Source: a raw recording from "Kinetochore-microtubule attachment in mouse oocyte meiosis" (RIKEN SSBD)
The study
The authors ask how the stability of attachments between kinetochores and spindle microtubules is regulated in space and time during meiosis I in mouse oocytes, considering Aurora B/C kinase, the phosphatase PP2A-B56 and the stretching of bivalents.

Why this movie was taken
It is one recording of many, from a set comparing oocytes expressing mNeonGreen-Nsl1, PP2A-B56ε-mNeonGreen or PP2A-B56ε-mNeonGreen-Nsl1. Nsl1 is a kinetochore protein, so joining B56ε to it is presumably meant to place the phosphatase at kinetochores. Which fusion this oocyte had is not recorded. Left panel: confocal fluorescence, maximum projection of 17 planes 1.5 µm apart; green is the fusion, magenta is H2B-mCherry (chromosomes). Right panel: transmitted light, middle plane only. Field 30 µm, 0.068 µm per pixel; 90 frames about 10 min apart, 0 to 891.7 min. The stage at the first frame is not recorded. Projection hides depth. Images are smoothed, gamma 0.8, with one fixed contrast per channel; a weak channel may show mostly background, and bleaching is uncorrected. Whole-field jumps are probably microscope re-centring. Nobody chose this recording for what it shows; it may be uneventful.

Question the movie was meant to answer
Where is the green fusion relative to the chromosomes over time, and how do the chromosomes behave in an oocyte expressing it?

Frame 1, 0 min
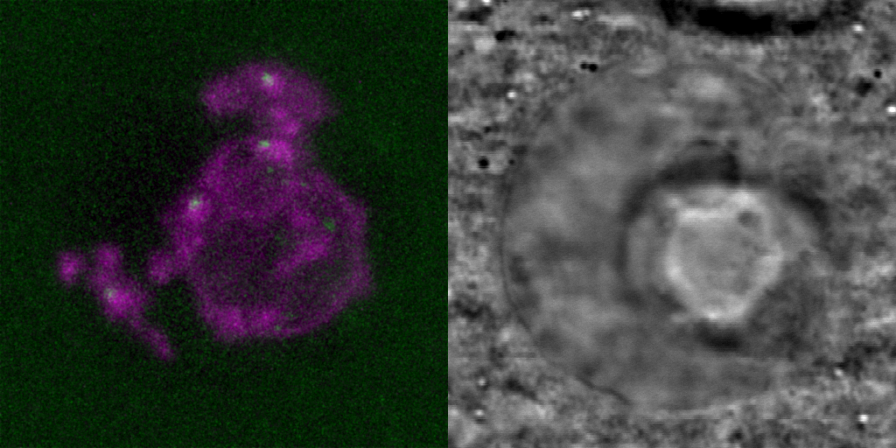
This mouse oocyte is still in prophase I: its nucleus, the germinal vesicle, is intact, with a smooth boundary about 21 µm across in transmitted light and a large nucleolus inside. H2B-mCherry shows chromatin wrapped around the nucleolus, with strands and clumps reaching into the nucleoplasm. The 20 bivalents have not condensed into separate bodies, and no spindle can have captured them yet.

If meiosis resumes, CDK1 activation should break down the envelope and condense the bivalents, and microtubules will assemble a spindle around them. In mouse oocytes, stable kinetochore attachments form gradually over hours: Aurora B/C phosphorylation weakens microtubule binding, while PP2A-B56 opposes it. As homologues are pulled toward opposite poles, bivalents stretch, which may shift this balance. Nsl1, a Mis12-complex subunit, sits at kinetochores, so fusing B56ε to it tests whether added phosphatase there changes attachment and chromosome behaviour.

The fusion already forms a few small foci on the brighter chromatin clumps, probably clustered centromeres. Its faint diffuse signal is stronger in the cytoplasm than in the nucleoplasm, so the envelope apparently still separates the two pools, although part of that haze may be background. Centromere-like foci would suit an Nsl1-containing fusion, but do not identify the construct.

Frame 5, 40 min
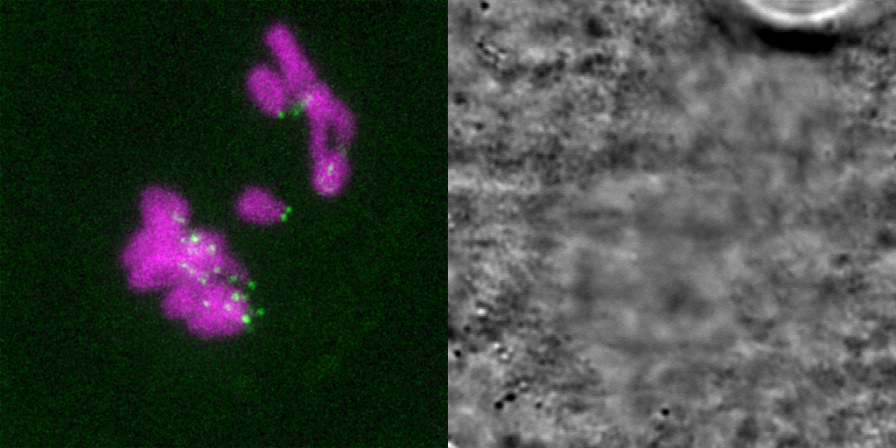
The oocyte has resumed meiosis: its germinal vesicle broke down between 10 and 20 min, putting it in early prometaphase I. At 10 min the nucleus and nucleolus were still recognisable, though the nuclear boundary had become faint and uneven. By 20 min both had gone, leaving a granule-poor zone, and the H2B-mCherry chromatin had collapsed into a bright, compact mass. This is the abrupt switch expected from CDK1 activation.

The mass then loosens into separate bodies, with one probable bivalent standing alone by 40 min. The fusion's few clumps resolve into many small dots, supporting centromeres that were clustered and are now coming apart. Several dots lie at chromosome tips or just beyond the H2B edge, as expected for kinetochores on telocentric mouse chromosomes. In the larger group they gather mostly on one side, so nascent microtubules may be pulling or orienting them there, but microtubules are unlabelled. No metaphase plate has formed.

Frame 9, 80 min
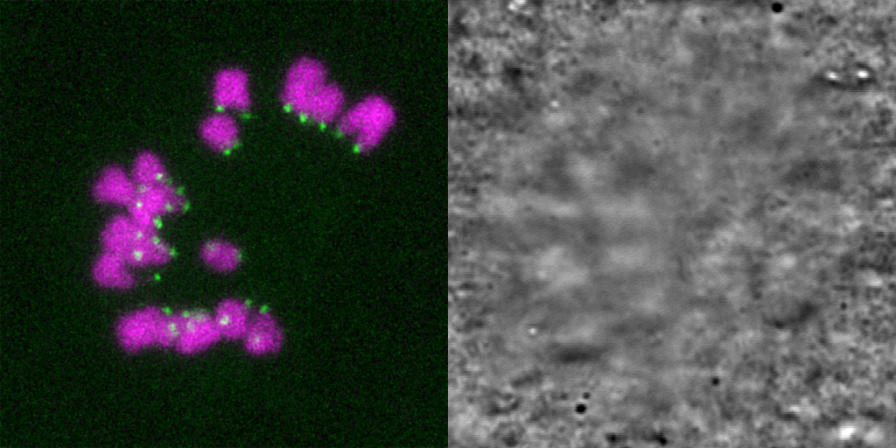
The bivalents are spreading into an open arc around a chromosome-free centre, with their kinetochores facing inward. The larger group splits by 60 min and continues to loosen, while the lone bivalent moves in beside the smaller group. By 80 min most foci of the fusion lie along the arc's inner edge and the H2B-rich arms point outward, extending the one-sided bias seen at 40 min to nearly the whole set. In other mouse oocytes, early microtubules form a ball that pushes arms outward and carries chromosomes into a prometaphase belt. A similar unlabelled ball probably fills this centre, which stays granule-poor in transmitted light.

On several separate bivalents, paired foci sit at the same inward end, so the homologous kinetochores are not yet pulled apart. This suits lateral or unstable attachments before biorientation. One small bivalent inside the arc carries foci toward opposite ends, but may lie above or below the ball and shows no obvious stretching.

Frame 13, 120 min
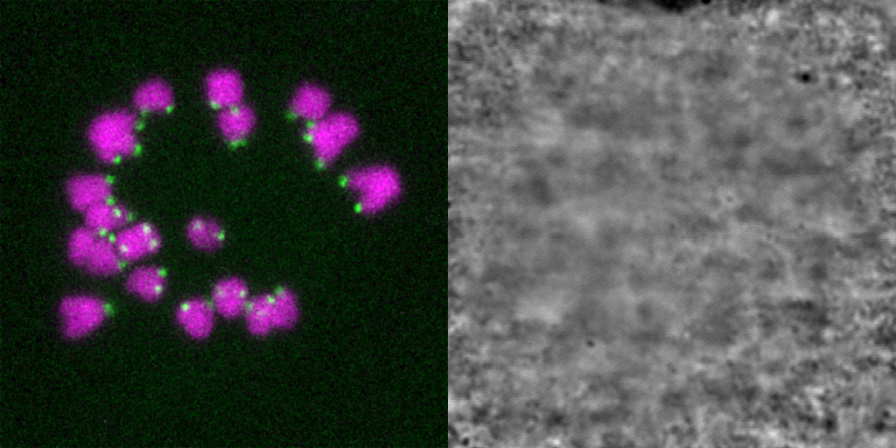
The bivalents are spreading around the presumed microtubule ball and are now mostly individualised, forming a looser prometaphase belt that is still open on one side. The left-hand cluster and the lower row break up mainly between 90 and 110 min, and by 120 min many bivalents stand alone or only touch. The arc's overall span barely changes, so they are redistributing along it rather than being driven much farther out. Probably arms are pushed outward while kinetochores slide along microtubules at the ball's surface.

Most kinetochores still face inward. The isolated bivalent at the right end opens into a V from 90 min, with a focus of the fusion at each inward tip, about 2 µm apart. Its homologous centromeres have splayed, perhaps under pulling, but both still lie on the same side, so this is not clear biorientation. The small inner bivalent keeps its opposed foci without lengthening. The fusion remains on kinetochores, with no convincing gain or loss, and no metaphase plate has formed.

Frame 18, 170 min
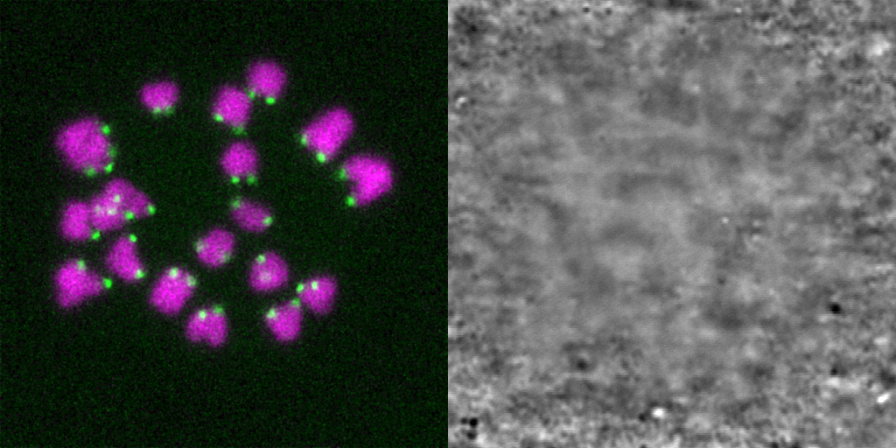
The oocyte remains in prometaphase I about 2.5 h after germinal vesicle breakdown, with bivalents still repositioning individually around the presumed microtubule ball. The belt keeps its width, but several members now cross its projected interior. One bivalent drops about 2.5 µm from the upper arc with its kinetochores leading. Another leaves the lower left for the interior, moving about 5 µm, while the left-hand bivalents regroup. Pulling on kinetochores or lateral sliding over the ball's surface could do this; projection cannot separate inward travel from passage above or below it.

More homologous kinetochore pairs look splayed. Foci of the fusion on one triangular left-hand bivalent and the lower-left one now mark separate corners, and the right-end V persists. These pairs still mostly face inward, so stable biorientation remains unlikely. The small inner bivalent's opposed foci separate from about 1.8 to 2.4 µm, perhaps an early stretch, though tilting could produce this. The fusion's kinetochore signal has risen by roughly a quarter since 120 min while H2B has not, so kinetochores are probably still recruiting it. No metaphase plate has formed.

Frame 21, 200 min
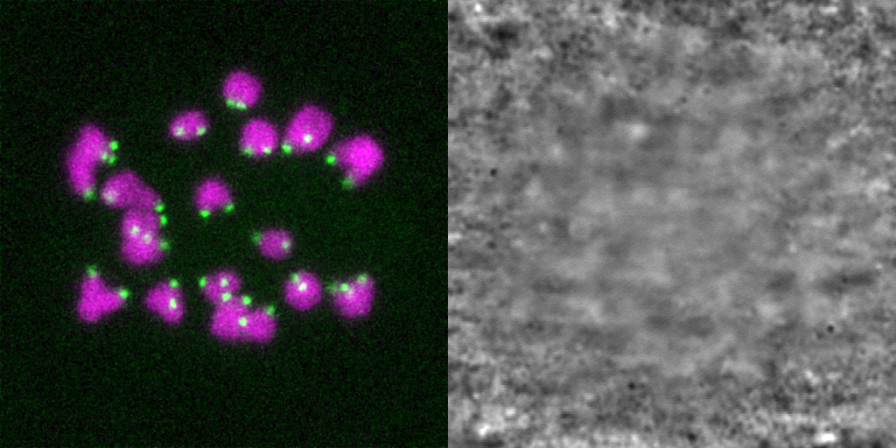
The oocyte is still in prometaphase I, about 3 h after germinal vesicle breakdown: homologous kinetochores are splaying on individual bivalents, but nothing aligns them into a shared plate. On the upper inner bivalent, which moves about 3 µm toward the lower left, the paired foci of the fusion open from about 1.1 to 1.6 µm while both still lead the same way. This is probably uneven pulling on the two homologues, and not biorientation.

One left-hand bivalent, resolved from its cluster by 190 min, is elongated with foci at opposite ends, 3.2–3.5 µm apart. It is the best candidate yet for tension across a bivalent. The small inner bivalent's foci instead return to about 2.1 µm, so the early stretch suggested at 170 min was probably tilt.

Another inner bivalent drops beside the lower row, mostly after 190 min, and the uppermost two change places. Such exchanges suit short-lived or lateral microtubule attachments. Kinetochore signal of the fusion remains steady.

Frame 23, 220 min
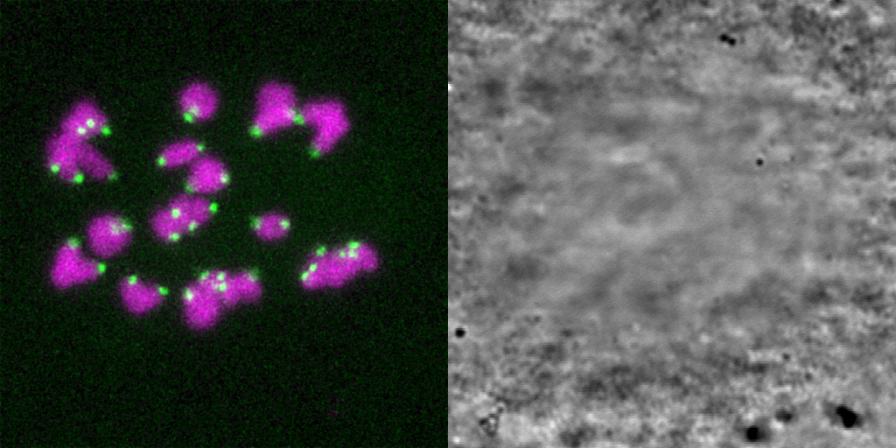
The oocyte remains in prometaphase I, but homologous kinetochores are now being drawn apart more strongly on several bivalents. On a small upper bivalent, the foci of the fusion open from about 1.5 to 2.8 µm, mostly after 210 min. They come to sit at opposite ends, and the H2B body lengthens and narrows. Its inward neighbour opens from about 1.3 to 2.5 µm, and a larger upper-right bivalent and one in the lower row also splay.

Pulling on the homologues in opposite directions probably explains this, with the small upper bivalent the best new candidate for biorientation; tilting could contribute. The three upper pairs lie at similar angles, a tentative hint that a shared bipolar axis is forming in the presumed microtubule ball.

Exchange continues: the upper inner bivalent joins another from the left, and the lower-right bivalents cluster. The left-hand tension candidate is obscured by a neighbour, so persistent stretch there is unconfirmed. Kinetochore signal stays steady, without a metaphase plate.

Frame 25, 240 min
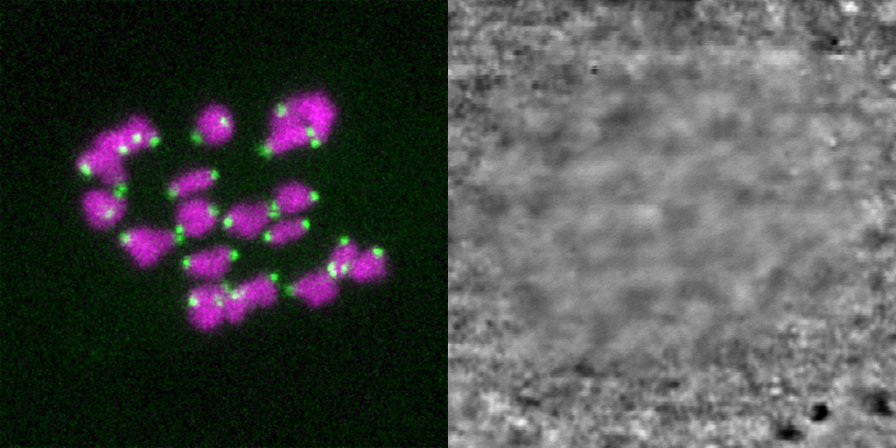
The oocyte is biorienting many of its bivalents about 3 h 40 min after germinal vesicle breakdown, and the tentative shared axis from 220 min is now well supported. By 240 min, at least seven interior and neighbouring bivalents carry foci of the fusion toward opposite ends along similar slanted lines. This probably reflects the presumed microtubule ball becoming bipolar, so homologues are pulled along one axis.

The small upper bivalent stays stretched at 2.8–3.0 µm, making momentary tilt less likely. The lower-left bivalent joins the lower row, then its inward-facing V opens into an end-to-end arrangement, from about 2.2 to 3.2 µm. The left triangular bivalent moves inward and opens from 2.6 to 3.6 µm. The probable small inner bivalent reaches 2.7 µm, mainly after 230 min, and even the top bivalent's pair splays.

Congression lags: interior bivalents lie end to end as well as side by side, and outer clusters persist, without a metaphase plate. The fusion remains on kinetochores as tension apparently rises.

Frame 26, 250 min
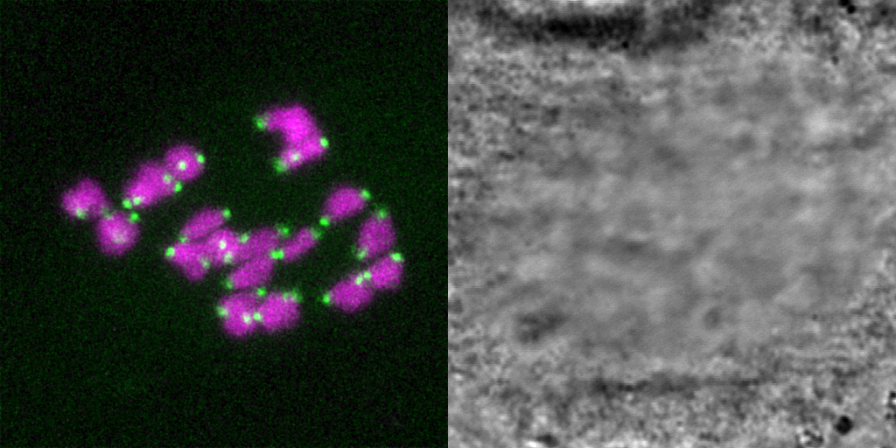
The oocyte keeps many bivalents bioriented in prometaphase I while their shared pulling axis turns. The upper inner bivalent, the small inner one, their right-hand neighbour and the bivalent above the lower row still carry foci of the fusion at opposite ends, about 2.7–3.5 µm apart. Their kinetochore axes all tilt about 10–25° in the same direction. This probably reflects rotation of the presumed bipolar spindle, though the surrounding cytoplasm also shifts, so rotation of the whole oocyte could contribute.

Biorientation still outpaces alignment. Several interior bivalents pack together, perhaps beginning to congress, but the right-hand one moves about 3 µm outward and no plate forms. The formerly isolated top bivalent has probably joined the left-hand group. In the upper-right pair, one kinetochore now leads a drawn-out chromatin tip, suggesting local pulling, though overlap leaves its partner uncertain. The fusion stays on kinetochores without clear gain or loss.

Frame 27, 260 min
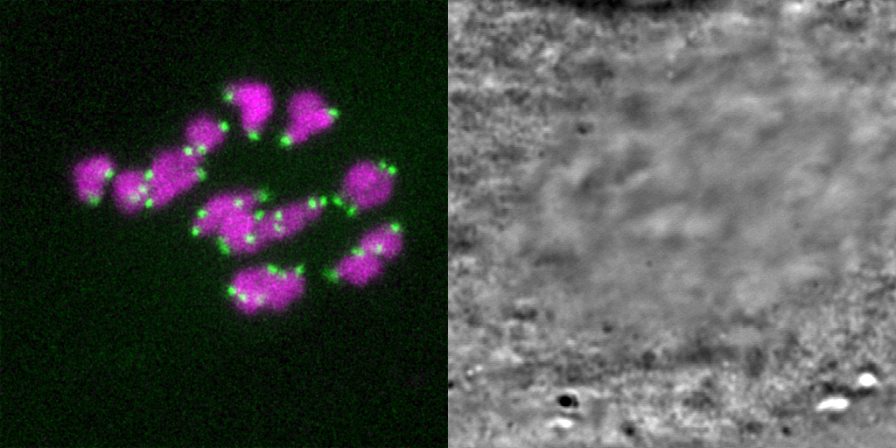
The oocyte keeps its bivalents under opposing pull and begins to bring neighbours into register on the shared slanted axis. On the right, two bivalents that lay apart at different angles now overlap side by side, with paired foci of the fusion at each end, about 3.8 µm apart. Two interior bivalents likewise show paired foci at both ends. Spindle forces are probably turning and sliding them along common microtubule tracks, though projection could hide depth between them.

The upper-right pair separates, resolving its uncertain partners. The right-hand member carries foci at opposite ends, about 3.6 µm apart along the shared axis. Its neighbour remains bent, with separated foci lying off that axis and chromatin drawn toward one of them, so its attachment still looks imperfect.

Alignment is local: the left-hand chain and lower-right pair still lie end to end, and no common plate exists. Kinetochore signal holds steady.

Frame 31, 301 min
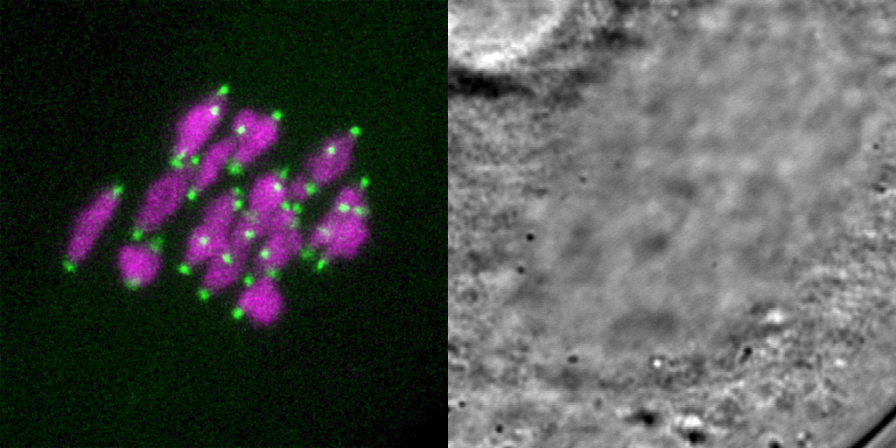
The oocyte has moved from local to nearly global biorientation: most bivalents now lie parallel and are drawn into long, narrow bodies, so opposing pull on homologues has clearly strengthened. The left-hand outlier shows it best. Its foci of the fusion separate steadily from about 2.1 µm at 260 min to 4.2 at 281 and 6.1 at 301, a sustained stretch that tilt alone is unlikely to explain.

The bent upper bivalent has probably swung onto the shared axis by 281 min, overlapping a neighbour with paired foci at each end, which suggests its faulty attachment was corrected. The common axis steepens by roughly 25°; surrounding cytoplasm shifts too, so the whole oocyte may be turning.

Congression still lags. Bivalents form a broad, staggered array, and the lower-left and lowest ones remain rounded, the lowest with foci on one side. The fusion stays on kinetochores despite the stretching. Elsewhere, tension is thought to separate kinetochores from centromeric Aurora B/C, favouring stable attachment.

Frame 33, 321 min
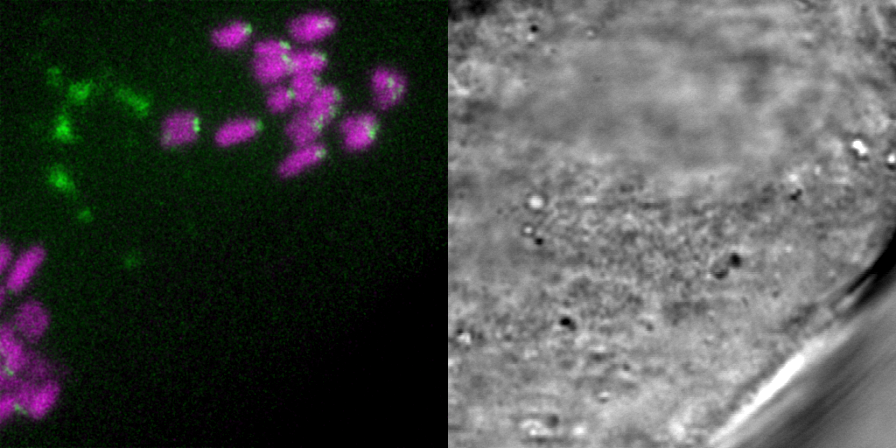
The oocyte has entered anaphase I about 5 h after germinal vesicle breakdown, without having formed a metaphase plate. By 311 min most of the long bivalents have given way to smaller bodies with foci of the fusion at one end, leading toward one of two opposite poles. Homologues are coming apart, probably as separase cleaves arm cohesin. Some central bodies still overlap or have foci at both ends, so separation looks uneven. By 321 min the two sets lie at least 20 µm apart. One is partly out of view; in the other, two chromosomes trail, their kinetochores still facing the pole.

Two sibling oocytes, their constructs also unrecorded, took about 7 and 8 h and had aligned better first. Kinetochore-targeted phosphatase might hasten attachment stability and checkpoint silencing, but without the construct's identity that is a guess.

Kinetochore signal falls by about half, while chromatin-free patches of the fusion appear midway between the sets, probably on the central spindle. A KIF4A-PP2A-B56 complex acts there in other cells (PMC7108865). Neither sibling shows patches in its early anaphase views, so they tentatively favour a B56ε-containing fusion over Nsl1 alone. No polar body is visible yet.

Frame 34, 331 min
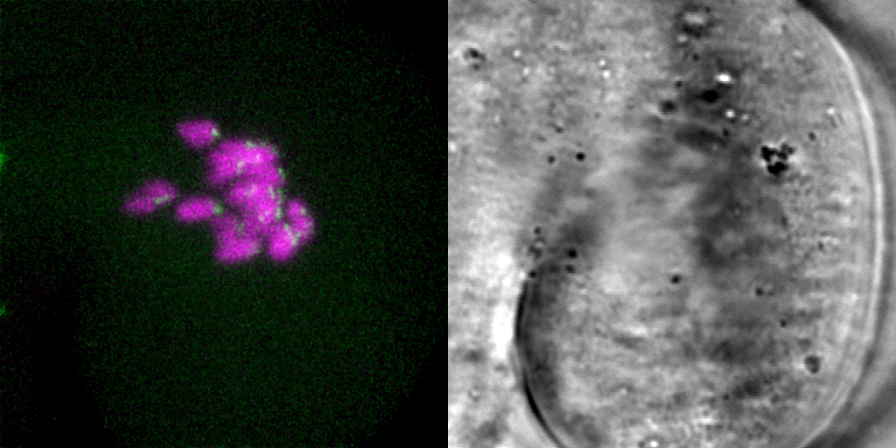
The oocyte is starting cytokinesis about 10 min after the homologue sets were clearly apart. A deep cleft, absent at 321 min, cuts into the cytoplasm between the set in view and the patches of the fusion, now at the edge of view. This is probably the actomyosin furrow, positioned by central-spindle signals. The lobe holding the chromosomes stays joined to the cytoplasm above, so abscission is incomplete. At about 24 µm wide and over 30 µm long, it would make a large polar body, but its full size and the other set are out of view.

The leading chromosomes gather into a compact group, with most visible kinetochores still facing outward, as in late anaphase. The set keeps its distance from the central patches, so poleward travel has probably slowed. Three chromosomes still trail; the rearmost now carries its foci mid-body and not at its leading end, perhaps as pulling relaxes or it turns. Kinetochore signal stays weak.

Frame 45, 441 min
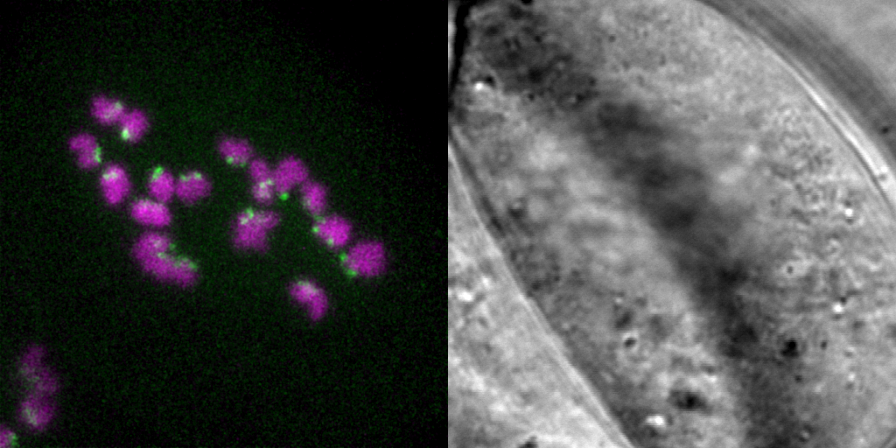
The chromosome set in view has passed from telophase I into what is probably prometaphase II. Its chromosomes pack into one mass from 351 to 381 min, loosen by 401, and by 441 lie as roughly 18 resolved bodies in two facing groups, close to the 20 dyads expected. No nucleus re-forms in transmitted light, as is usual between the meiotic divisions, so returning CDK1 activity is probably rebuilding a spindle.

This split is not clearly anaphase II: the count is too low for 40 separated chromatids, and many kinetochores face the gap between groups. It resembles the earlier belt, with unlabelled microtubules probably pushing arms outward. No metaphase II plate has formed.

The fusion's foci fade to about a quarter of their pre-anaphase brightness around 371 min, although H2B is bright there, and recover to about 60% by 401 min, suggesting kinetochore rebuilding.

Cytokinesis has advanced: a continuous boundary separates the cells in view. H2B-labelled chromosomes beyond it are probably the other set. The tracked set's cell, a rounded body about 21 µm across and over 30 µm long at 381 min, is probably an oversized first polar body, though its neighbour's full size is out of view.

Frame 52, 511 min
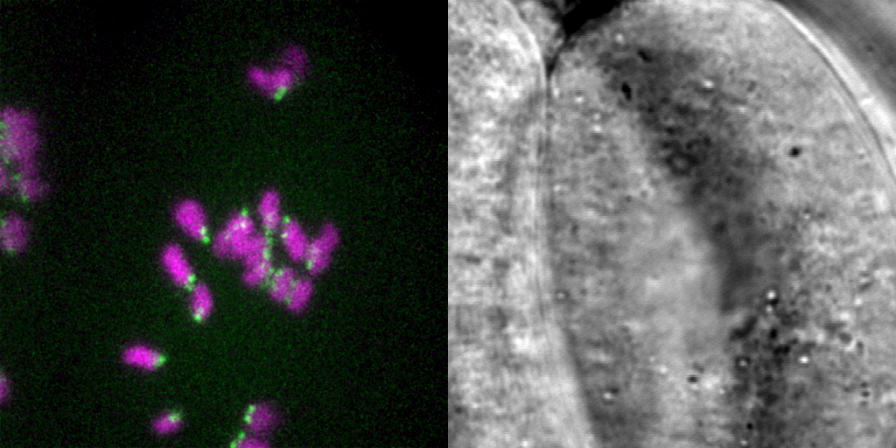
The chromosomes in view are in prometaphase II, spreading around what is probably a new microtubule ball while sister kinetochores stay together. The two facing groups at 441 min become one open belt by 451 min, which argues against anaphase II. By 491 min many bodies are well isolated, with fusion foci at the inward end, often as close pairs about 0.7 µm apart. That suits dyads with sister kinetochores on the same side, not yet bioriented.

Neighbours regroup repeatedly, as in the meiosis I belt, suggesting lateral or short-lived attachments. Between 501 and 511 min the right-hand members close into a cluster with foci lined up between bodies, but others stay scattered, one or two of them about 12 µm away toward the cell's tip. The ball's shape may be changing, or the belt may have turned; no metaphase II plate exists.

The neighbouring cell's chromosomes also stay condensed, with foci, as its shared boundary swings. Kinetochore signal holds steady.

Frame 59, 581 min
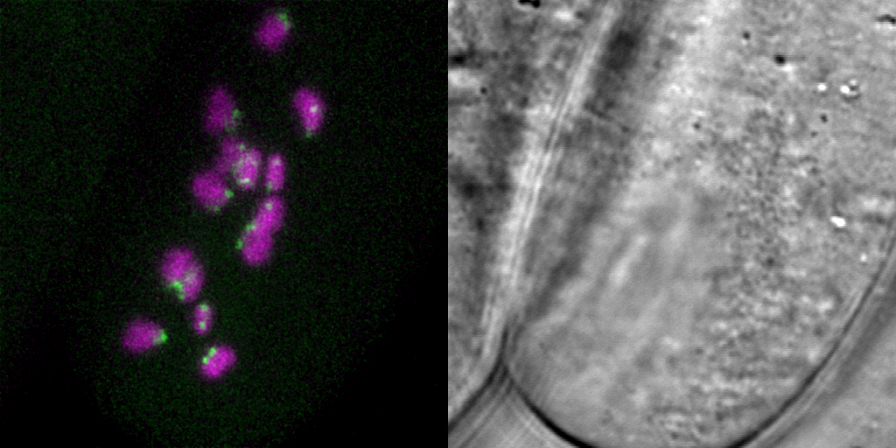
The tracked chromosomes remain in prometaphase II, more than four hours after anaphase I, and now string out along the long axis of the probable polar body without congressing. Most dyads draw into a compact group by 521 min, then spread into a staggered column that reaches nearly 30 µm by 561–571 min. By 581 min about a dozen bodies span roughly 22 µm, though others may be hidden or out of view. The presumed microtubule ball has probably elongated, with dyads riding along its length. The cell turns as well, as its boundary swings, so a belt seen edge-on could contribute.

Most fusion foci still sit as close groups at one end or side of a body. A few dyads show two foci spaced along their length, perhaps sister kinetochores beginning to orient apart, but no shared axis persists. Faint streaks parallel to the column in the granule-poor zone may be spindle fibres. Foci dim by about a third from 511 min and H2B by about a fifth, so bleaching or depth probably explains much of it. Kinetochores stay clearly marked, so the missing plate reflects poor alignment rather than obvious fusion loss.

